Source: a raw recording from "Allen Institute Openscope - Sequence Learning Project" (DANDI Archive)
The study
Head-fixed mice on a running wheel passively watch three 2 s greyscale natural movie clips (A, B, C) while a multi-plane two-photon microscope images four visual cortical areas at two depths each. Random-order sessions come before and after training sessions, in which A-B-C repeats for 50 min, followed by 20 min of random order. The project asks whether cortical neurons come to predict a learned sequence, and whether this is common to several areas.

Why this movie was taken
It is one excerpt of many, not chosen for its content. Awake male mouse 680787 (102 days, Cux2-CreERT2;Camk2a-tTA;Ai93) has two earlier training sessions on record. This is 45 min into the session, repeats 453-463 of 500. One plane of posteromedial visual cortex (PM) is shown, 257 µm deep. GCaMP6f in upper-layer excitatory neurons brightens when a cell fires. Left: fluorescence, fixed contrast. Right: dF/F against each pixel's median in this clip, 0% black to +44% white, so steady brightness is removed; flickering speckle is noise. 142 frames over 59.26 s, about 0.42 s each (four raw frames averaged), smoothed; 1.21 µm per pixel. Clips run back to back: A starts at 0.7 s, B at 2.7 s, C at 4.7 s, repeating about every 6 s. Recorded running speed is about zero throughout. Motion was corrected by the authors; bleaching was not corrected.

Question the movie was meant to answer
Which cells in this field change brightness, when, and does their activity bear any relation to the clips of the repeated sequence?

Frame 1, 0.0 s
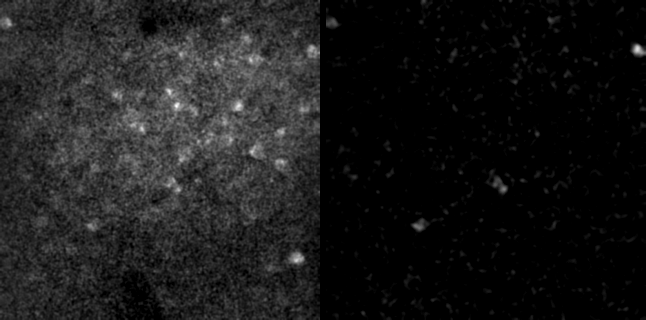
Upper-layer excitatory neurons of area PM, a higher visual area that receives input from primary visual cortex, are mostly quiet here, with a handful holding raised calcium. When such a neuron spikes, voltage-gated channels admit calcium, which binds GCaMP6f. The signal rises quickly but fades over some hundreds of milliseconds, so each 0.42 s frame reports recent firing rather than single spikes. Excitatory drive from the eye's pathway and from other cortex, held in check by local inhibition, normally keeps firing in these layers sparse. The experiment asks whether hundreds of A-B-C repeats have tied some of that firing to particular clips, or even to the clip about to come.

This frame falls late in clip C, just before A. A cell at the right edge is well above its own median, while a close pair near the middle, a cell below and to their left, and one in the upper left corner are more weakly raised. The brightest cell in the raw image, at lower right, is dark in dF/F, so its fluorescence is near its usual level and probably reflects high indicator content or steady calcium. The dark gaps at top and bottom are probably blood vessels. One frame cannot separate a response to C from spontaneous firing; recurrence at the same phase would be the test.

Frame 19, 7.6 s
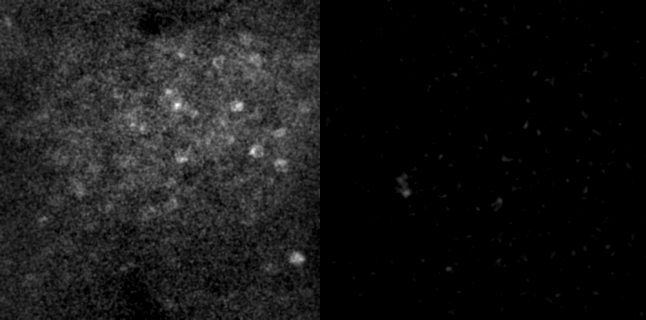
The neurons active at the start fell silent, and others took brief turns in all three clips. The right-edge and corner cells were dim by 0.4 s. The middle pair peaked then and faded by 1.3 s. The cell below and left of the pair dipped at 0.8 s and flared again at 1.3 s, 0.6 s into A, probably a second burst, then was gone by 1.7 s. Within A, an upper-left neuron (0.8 s) and a middle one (1.7 s) each fired for about one frame. Such short transients fit a few spikes.

Early and mid B were quiet, until a lower-left cell rose at 4.6 s. Around the start of C the field rose weakly and evenly, and within it a central neuron fired at 5.5 s, 0.8 s into C. A right-hand cell lit at 6.7 s, at the switch to A, and by 7.6 s only a left-hand cell is modestly raised.

At 6.3 s, near the opening frame's phase in C, none of the first active cells is evident. That weakens a reliable C response, though one repeat cannot exclude one.

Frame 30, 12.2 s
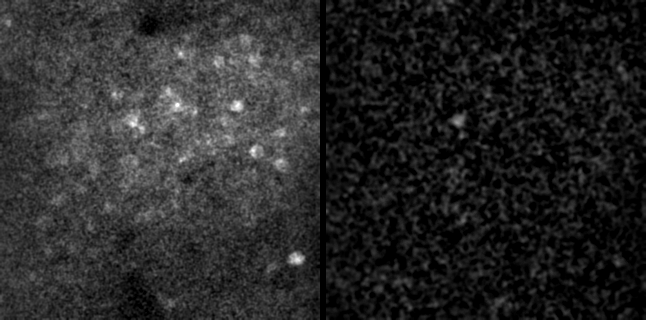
Firing stayed sparse and passed to different neurons. The left cell that was active in mid A was near baseline by 8.4 s. In the second half of B, at 10.1 s, the lower-right neuron brightened strongly, with weaker rises in a cell at upper right and one near the middle. The lower-right neuron was fading by 10.5 s and had nearly settled by 11.3 s, as expected after a brief burst of spikes. Its usual brightness therefore does not mean it is unresponsive: it can still report new firing.

A cell cut by the right margin also lit weakly in B; it lies well below the right-edge cell of the opening frame, so it is a different neuron. A neuron left of centre rose 0.2 s into C at 10.9 s, fell quiet, and is active again now, late in the same clip, which suggests two separate bursts.

The haze returned in B, dropped before C and is back now, so it is not tied to the start of C. It rises evenly over cells and vessels without any loss of soma sharpness, which fits out-of-focus neuropil or a global brightness change better than movement.

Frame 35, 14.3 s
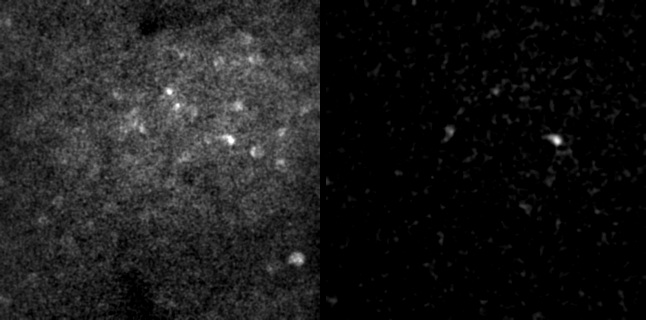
Neurons took turns firing briefly through clip A, with more of them joining than in earlier intervals. The left-of-centre neuron stayed raised to 12.6 s, around the switch from C to A, when one cell at right and one at far left also brightened. All three were near baseline by 13.0 s, then the left-of-centre neuron flared again at 13.4 s, probably a second burst. Falls this complete within one frame are quick even for GCaMP6f, so only a few spikes were probably involved.

At 13.9 s, an upper-right cell, a cell above the middle, one right of centre and two neighbours at lower left rose together, suggesting shared drive or chance overlap. By 14.3 s, late in A, most had faded and a further neuron right of centre had lit, with an extension that may be a dendrite or another cell.

The left-of-centre neuron has now fired early in C, late in C and in A, so its activity is not confined to one clip. The haze came and went within A, again arguing against clip locking.

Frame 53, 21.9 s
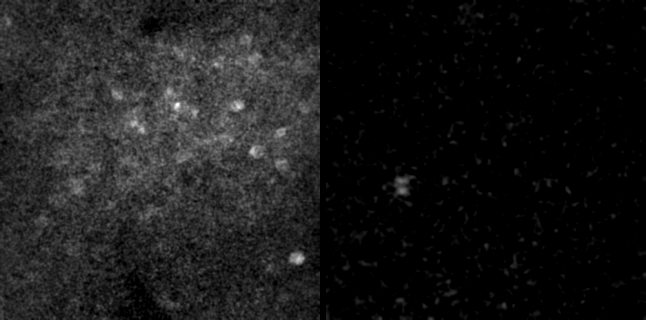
The lower-right neuron fired by far the strongest burst so far. Its soma was already slightly raised at 15.1 s, 0.3 s into clip B, and reached the top of the dF/F scale at 15.6 s, with thin processes lit alongside it, one running toward the middle of the field. These are probably dendrites, where back-propagating spikes can open calcium channels. The processes had faded by 16.0 s, but the soma stayed near its peak to 17.2 s and decayed through C, settling by about 20 s. That tail outlasts the earlier one, suggesting a larger calcium load or some continued firing.

This neuron has now fired in B on two successive repeats, making it the best candidate for a clip response. However, it is quiet now, about 1.1 s into the next B, and did not respond in the first, so any tuning would be unreliable.

Two right-hand neighbours fired together at 17.2 s, 0.4 s into C, and a far-left cell rose weakly with them. A small cell near the top rose in A at 19.3 s, then the left-of-centre neuron at 19.8 s. The left-hand neuron last seen in mid A at 7.6 s is active now, in B. The haze appeared in B, early C and A, again without a fixed phase.

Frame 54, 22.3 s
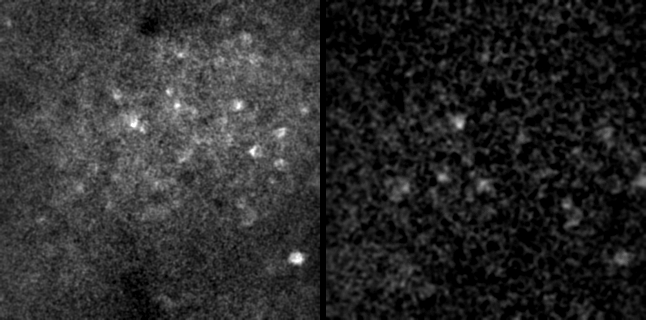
Several neurons rose together late in clip B, as the left-hand neuron active a moment ago faded to a weak residue. A neuron left of centre rose most clearly, with two smaller ones below it, a cell on the right margin and a faint pair at lower right of centre.

The lower-right neuron also rose modestly, about 1.5 s into B. With its stronger rises at about 1.4 and 0.8 s into the two previous Bs, this softens the earlier verdict that it had missed this repeat. If real, its response varies in size and timing, as in primary visual cortex, where neurons answer a repeated movie with sparse episodes of varying gain [PMC8397750]. The right-margin cell also lit late in B at 10.1 s.

However, the haze returned in the same frame. The somata kept their position and sharpness, so a focus shift is not the likely cause, but a field-wide rise can still lift weak signals together. This is therefore weak support for B tuning.

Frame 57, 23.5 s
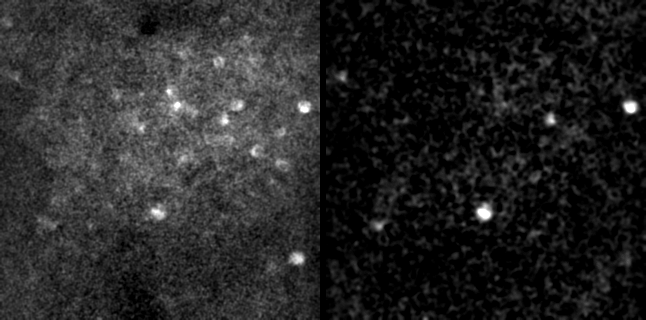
Two neurons fired strong bursts early in clip C, while the weak group from late B went quiet. Most of that group dimmed at 22.7 s, just before the switch to C, as the haze fell by about half. In that frame an upper-right cell and a lower-left one rose instead, so the change was a handover between neurons rather than a fall of the whole field.

A neuron below the middle and another right of centre were lit by 23.1 s. The first kept climbing, near the top of the dF/F scale 0.7 s into C, as expected if spikes outpace calcium clearance, while the second began to dim. A cell near the right edge, only faint at 23.1 s, then jumped to a similar peak. It lies above the right-margin cell of 22.3 s, so it is a different neuron. Because most neighbours stayed level, these local rises are probably true firing.

The far-left cell rose weakly again early in C, as it had at 17.2 s.

The staggered onsets could reflect different moments of C or independent firing; the next C will test this. The lower-right neuron's B signal did not persist.

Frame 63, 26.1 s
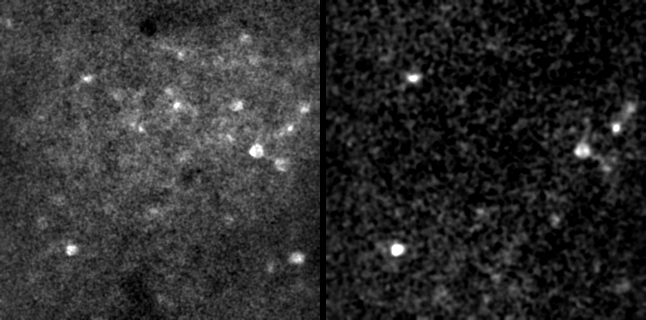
The right-edge neuron sustained its firing across the switch from C to A, staying at the top of the dF/F scale from 23.5 to 25.6 s and then falling steeply. The neuron below the middle stayed bright to 24.8 s, into the switch, and had dimmed to a modest level by 26.1 s, as calcium clearance overtook spiking.

Two adjacent cells above the middle flared together at 24.0 s, about 1.2 s into C, and were still raised at 24.4 s. The lower of them also fired early in C at 5.5 s, so it is worth following. They are not the opening pair, which lies well below them, and the right-edge cell of the opening frame lies higher than the one firing now. This is therefore not a return of the opening group.

The cell right of centre that lit early in C brightened again at the switch. In A, an upper-left neuron flared twice, a lower-left one lit abruptly, and another right-hand neuron built gradually to a bright soma with a thin process and a bright neighbour. With six or more cells raised, this is the busiest stretch so far, still without a common onset.

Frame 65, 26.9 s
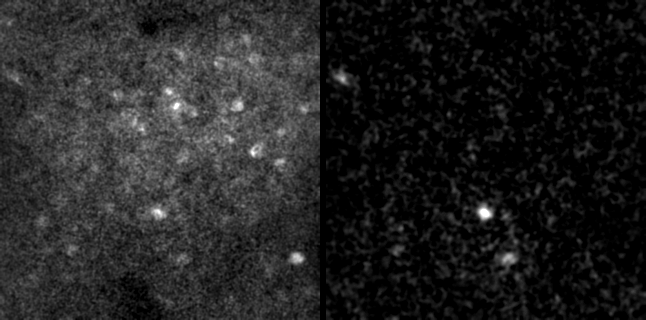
Activity passed to another set of neurons around the switch from A to B, as the late-A group went quiet. The right-hand neuron with the process dimmed through 26.5 s and was back near baseline by 26.9 s, its process no longer visible. The right-edge cell and the upper-left one also faded, consistent with calcium clearance after brief firing. The lower-left neuron stayed saturated to 26.5 s, then fell almost to baseline in one frame, a steep drop for GCaMP6f after so strong a signal. The image kept its focus, so this drop is left without a clear explanation.

The neuron below the middle, the one that burst in the preceding C, rose sharply by 26.5 s and stayed bright. Its rise began before B, so it is not a response to B's onset. Anticipation is possible, but a burst in two clips fits spontaneous or broadly tuned firing better. A far-left cell and one below the active neuron rose moderately by 26.9 s, while the lower-right B candidate was still quiet, only about 0.1 s into B.

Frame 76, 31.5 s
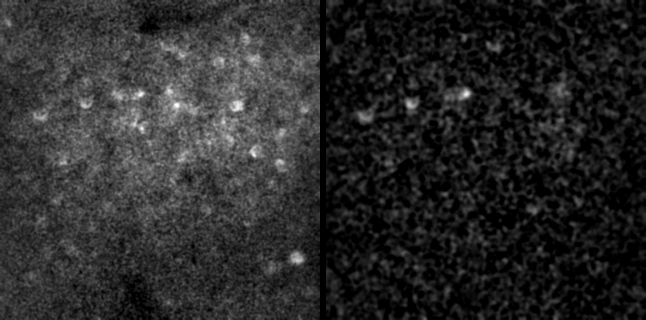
Small groups of neurons fired in B, then late in C, then early in A, with near silence between them. The first of two left-of-centre neighbours reached a strong signal 0.5 s into B, joined by the other at 27.7 s, while the neuron below the middle faded. All had settled by 28.6 s, consistent with calcium clearance after brief firing.

C now supplies the test set earlier. At 29.4 and 29.8 s, 0.6 and 1.0 s into the clip, neither the right-edge neuron nor the one below the middle rose, although both had been bright 0.7 s into the previous C. Their bursts were therefore unreliable or spontaneous. Instead, two neurons right of centre fired together at 30.3 s, 1.5 s into C, one of them among the steadily bright cells of the raw image. The lower-right B candidate stayed quiet throughout B, which weakens its case.

By 31.5 s, 0.7 s into A, the same two left-of-centre neighbours were raised again, now the other more strongly, with two cells farther left. Activity in B and then A argues against one-clip tuning. A small cell near the top is also raised, as it was in A at 19.3 s.

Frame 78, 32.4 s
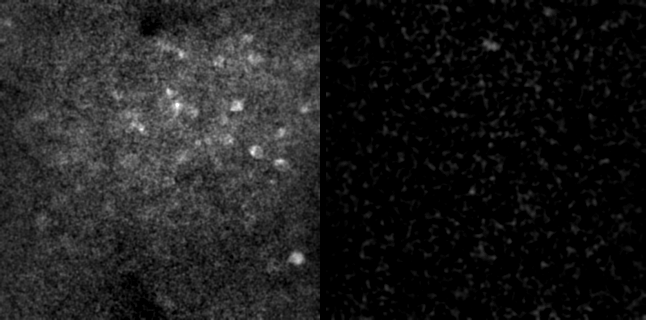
PM fell almost silent as clip A ran toward its end, and the left-hand group did not sustain its firing. The two left-of-centre neighbours and the two cells farther left all dropped to near baseline in one step by 31.9 s. Calcium clearance after a few spikes can be that quick, and the field's other somata kept their sharpness, so a shared end to brief firing is a fair reading. Weak rises in a left-hand cell and in the right-edge neuron lasted only that frame.

A small cell near the top stayed modestly raised throughout. It was also up in A at 19.3 s and faintly in A around 26 s, so it is a weak candidate for A-related firing.

The right-hand neuron that was bright late in A around 26 s gave no comparable burst: only a faint patch, nearer the centre, appeared at 31.9 s and was gone 1.6 s into A. That weakens the case for a late-A response. The haze also dropped within A, again without a fixed clip phase.

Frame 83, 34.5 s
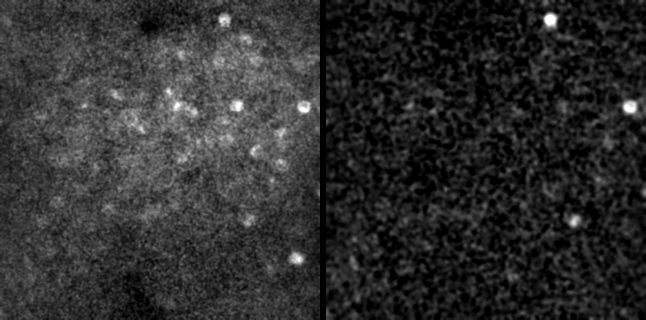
Firing in PM restarted in the second half of clip B, after near silence across the switch from A. Two or three neurons at lower right of centre rose weakly by 33.6 s, about 0.9 s into B. Only one stayed raised, and it was brighter at 34.5 s, consistent with continued spiking. A right-of-centre cell was raised for a single frame at 34.0 s.

By 34.5 s, about 1.8 s into B, a neuron near the top and one at the right edge had jumped to the top of the dF/F scale within one frame. The haze also rose, but most neighbouring somata stayed level, so these are probably true bursts. By position, the right-edge cell is the one that burst in the C near 24 s; firing before C begins could be anticipation, but one such event fits loose tuning or spontaneous firing equally well.

The lower-right B candidate stayed quiet throughout this B, a second consecutive miss that further weakens its case.

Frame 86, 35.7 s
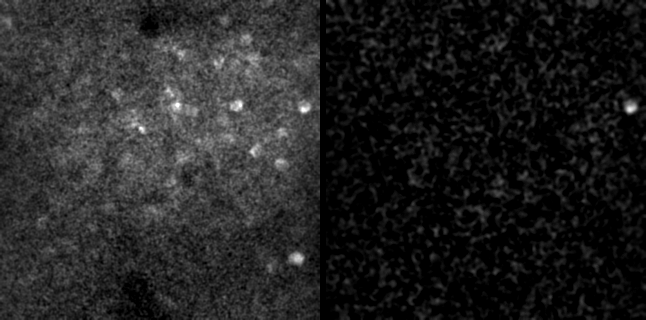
PM neurons fired in brief, separate bursts across the switch from B to C, and by about 1 s into C only the right-edge neuron was still clearly raised. The neuron near the top was already declining by 34.9 s, while the one at lower right of centre had dropped out completely, a rather abrupt fall for calcium clearance alone.

A neuron just beside the lower-right B candidate jumped to the top of the dF/F scale at 34.9 s, about 0.1 s into C, and was faint by 35.3 s. Its timing allows a response to the onset of C, but earlier C onsets showed no comparable burst. The B candidate itself stayed near its usual level.

The right-edge neuron stayed saturated at 34.9 s, dipped at 35.3 s and rose again by 35.7 s, probably renewed spiking, since the field's focus did not change. It has now been active in C on two of the last three repeats, yet began late in B this time, so its firing is at best loosely tied to C. The far-left cell rose for one frame 0.5 s into C, the phase at which it also rose in the Cs of 17.2 and 23.5 s.

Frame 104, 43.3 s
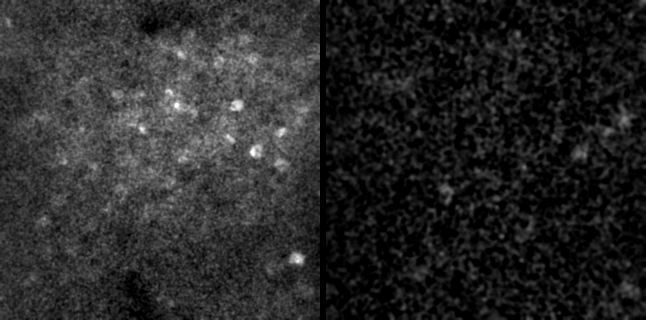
PM neurons fired in separate, repeated bursts that weaken several clip assignments. The neuron beside the lower-right B candidate saturated late in C at 36.6 s, dipped, then fired through most of A from 37.4 to 38.7 s and decayed in early B. Its earlier burst near the onset of C therefore no longer looks like a C-onset response.

The right-edge neuron burst in A at 37.4 s and again from 39.1 to 39.5 s, across the switch to B, but was quiet through the next C. That argues against tuning to C. A lower-middle neuron fired from late A at 38.7 s through B and into C, fading by 42.0 s. A left-hand neuron rose in mid A at 37.8 s, as it had weakly in the previous A.

The far-left cell, active since late A, was strongest 0.4 s into C, where it has risen before. A neuron in the lower-right corner fired late in C at 42.4 s, then faded.

The B candidate stayed level through most of B, rose slightly at its end, and peaked early in C at 41.2 to 41.6 s, about as high as its doubtful rise at 22.3 s. Even this cell is therefore not strictly confined to B. By 43.3 s, in early A, only weak signals remain.

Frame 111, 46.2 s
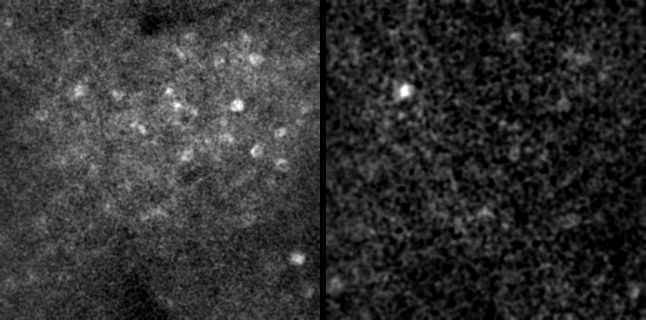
PM went almost silent through the rest of clip A, then neurons fired in separate, short-lived bursts during B. The remaining right-hand signals faded, and a left cell and a right-hand one rose weakly around 44.1 s; the left cell has now risen in mid A on three successive repeats, never strongly. By 44.6 s hardly any cell stood out.

By 45.4 s, about 0.6 s into B, a neuron just right of centre was bright, and the lower-right corner neuron had saturated. Both had dimmed sharply by 45.8 s, as expected if a few spikes were followed by rapid calcium clearance. The corner cell lies beyond the B candidate, on the side away from the neighbour that fired in C and A, so it is a third neuron. It fired in the preceding C too, which argues against one-clip tuning. The B candidate itself stayed at its usual level.

At 46.2 s, about 1.4 s into B, an upper-left neuron jumped to the top of the scale. The haze returned with it, but no other cell rose comparably, which favours a true burst.

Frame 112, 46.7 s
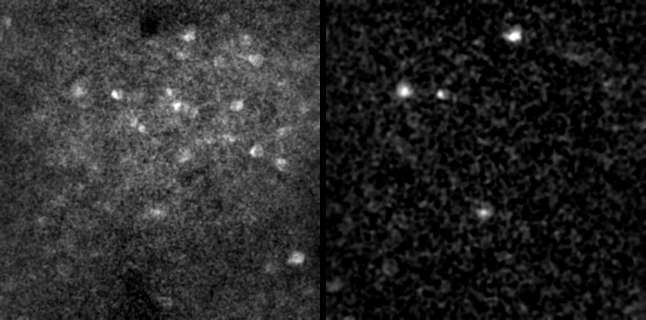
Several PM neurons are now firing together at the end of clip B, a small group rather than the field as a whole. The upper-left neuron remains bright, so its burst continued or its calcium has yet to clear. A neuron near the top and one at lower middle, both only faintly raised 0.4 s earlier, have brightened sharply, while a small cell just right of the upper-left one has appeared within one frame.

The haze fell as these cells rose, which argues against a general brightness increase, and the field's focus and position are unchanged, so these are probably true bursts.

The near-top neuron lies to the left of and below the one that burst late in B at 34.5 s, so it is a different cell and not a repeat of that event. The lower-middle neuron is the one active across the previous B-C switch, and the small cell is one of the two neighbours that fired in B at 27.3 to 28.2 s. Their rises began before C, so they are not responses to its onset. Late-B drive, anticipation or chance overlap all remain possible.

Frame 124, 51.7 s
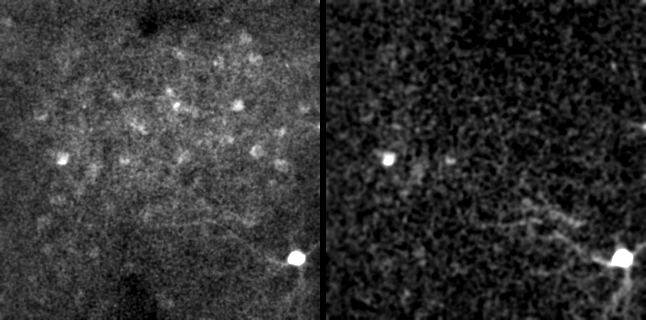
The lower-right neuron fired a powerful burst early in clip B, reviving its case as a B cell after a run of Bs without a clear burst. At 50.9 s its soma was at its usual level; by 51.3 s, 0.5 s into B, it was bright, and by 51.7 s saturated, with branching processes lit toward the middle of the field and others running down and outward. A connected tree lighting with its soma fits strong spiking that invades the dendrites, and haze could not mimic it. Its three clear bursts have all fallen in B, the two strongest at nearly the same phase, but a smaller rise peaked early in C at 41.2 s. It looks B-preferring and unreliable, perhaps gated by internal state, though so few events do not exclude chance.

The B-to-C group had nearly vanished by 47.5 s. The near-top neuron from that group then burst again at 48.8 s, at the switch from C to A, so it is not tied to late B. The left-hand neuron rose in A for a fourth successive repeat, now saturating from 49.6 s, dipped at 50.9 s, then brightened again in B. The corner cell also rose modestly in A.

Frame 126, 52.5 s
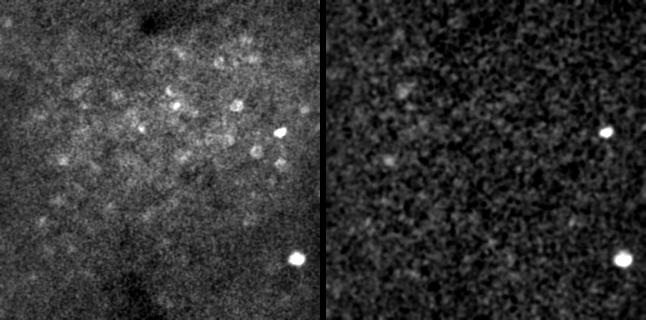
The lower-right neuron's dendrites lost their calcium signal well before its soma did. Most of the lit tree had faded by 52.1 s, leaving a weak downward stub, and all of it was gone by 52.5 s, yet the soma stayed saturated. Thin processes have more membrane per volume, so they can clear calcium faster; their smaller signal also sinks into the noise sooner, and saturation hides whether the soma is already declining. The same order was seen after the burst at 15.6 s.

The left-hand neuron held its signal to 52.1 s and then dropped to a weak residue. Within that same frame a right-hand neuron jumped from near baseline to the top of the dF/F scale, about 1.7 s into B, while its neighbours stayed level, so a true burst is likely. It lies below and inside the right-edge neuron that fired late in B at 34.5 s, so it is a different cell. It fired in C at 17.2 s, one of the pair seen there, so its firing is not tied to late B, and this single event gives no support for anticipation.

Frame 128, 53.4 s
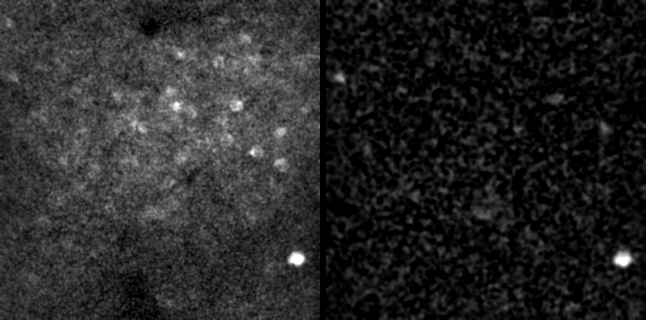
The lower-right neuron is still loaded with calcium well into clip C, while the rest of PM has gone nearly quiet. Its soma remains at or near the top of the dF/F scale at 53.4 s, about 2 s after its burst was first seen. That is long for GCaMP6f after a short burst, so continued spiking or a very large load that is slow to clear is likely. Because the rise began in B, this tail is not evidence of a C response, and no dendrites have relit.

The right-hand neuron's burst was brief: it fell by about half at 53.0 s, 0.2 s into C, and is now only faint. The left-hand residue has gone as well.

The far-left cell rose again by 53.4 s, 0.6 s into C. It has now risen at about this phase in the Cs of 17.2, 23.5, 35.3, 41.2 and 53.4 s, five of the nine so far, which is the most regular recurrence in the field. It has also been active in B and late A, so it prefers early C at most and does not signal it alone.

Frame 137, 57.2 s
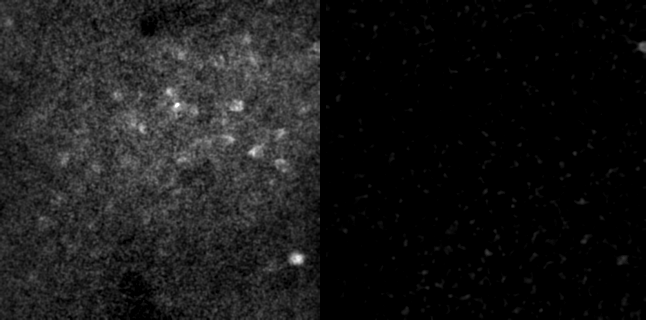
Clearance is now overtaking calcium entry in the lower-right neuron, while the rest of PM falls almost silent through clip A. Its soma stays near the top of the dF/F scale at 53.8 s, is clearly dimmer by 54.6 s, and is only a trace by 57.2 s. The smooth decline across C and A without renewed bursting fits one large load from the B burst. It has not refired, but only about 0.5 s of B has passed, before its strongest earlier phase.

An upper-right neuron saturated at 54.6 s, about the switch from C to A, with a short elongated structure at right, perhaps a dendrite. Only a faint soma remained at 55.5 s, and the structure was gone. A rise before A is not a response to its onset.

The field background then sank well below its usual level and stayed low, so weak activity may be hidden. A slow axial shift could explain this, as could reduced neuropil activity. A cell at the upper-right margin is modestly raised early in B.

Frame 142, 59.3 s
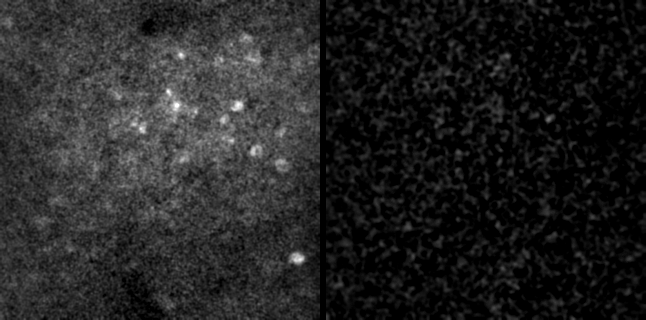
PM neurons stayed nearly silent through the rest of clip B and into C, and the lower-right neuron did not fire a new burst. Its soma kept only a faint trace from 57.6 to 58.4 s, covering the phases of its earlier bursts; a small rise at the switch to C at 58.8 s is too weak to call a burst. The score is now three clear B bursts and one doubtful rise in ten Bs, plus a rise in early C at 41.2 s, so it prefers B but is neither reliable nor confined to it. The right-edge and near-top neurons were also silent late in B, further weakening anticipation of C.

The upper-right margin cell faded by 57.6 s, when a lower-left cell rose for one frame. A small right-of-centre cell is weakly raised now, 0.5 s into C; it is the cell that fired strongly early in C at 23.1 s. The far-left cell did not join this time. Meanwhile the background recovered evenly across the field, so a hidden burst is unlikely in the later frames; returning neuropil activity could explain it.

Overall, this minute shows sparse firing with only loose timing to the clips: a few cells recur at one phase of the sequence, and none does so on every repeat.

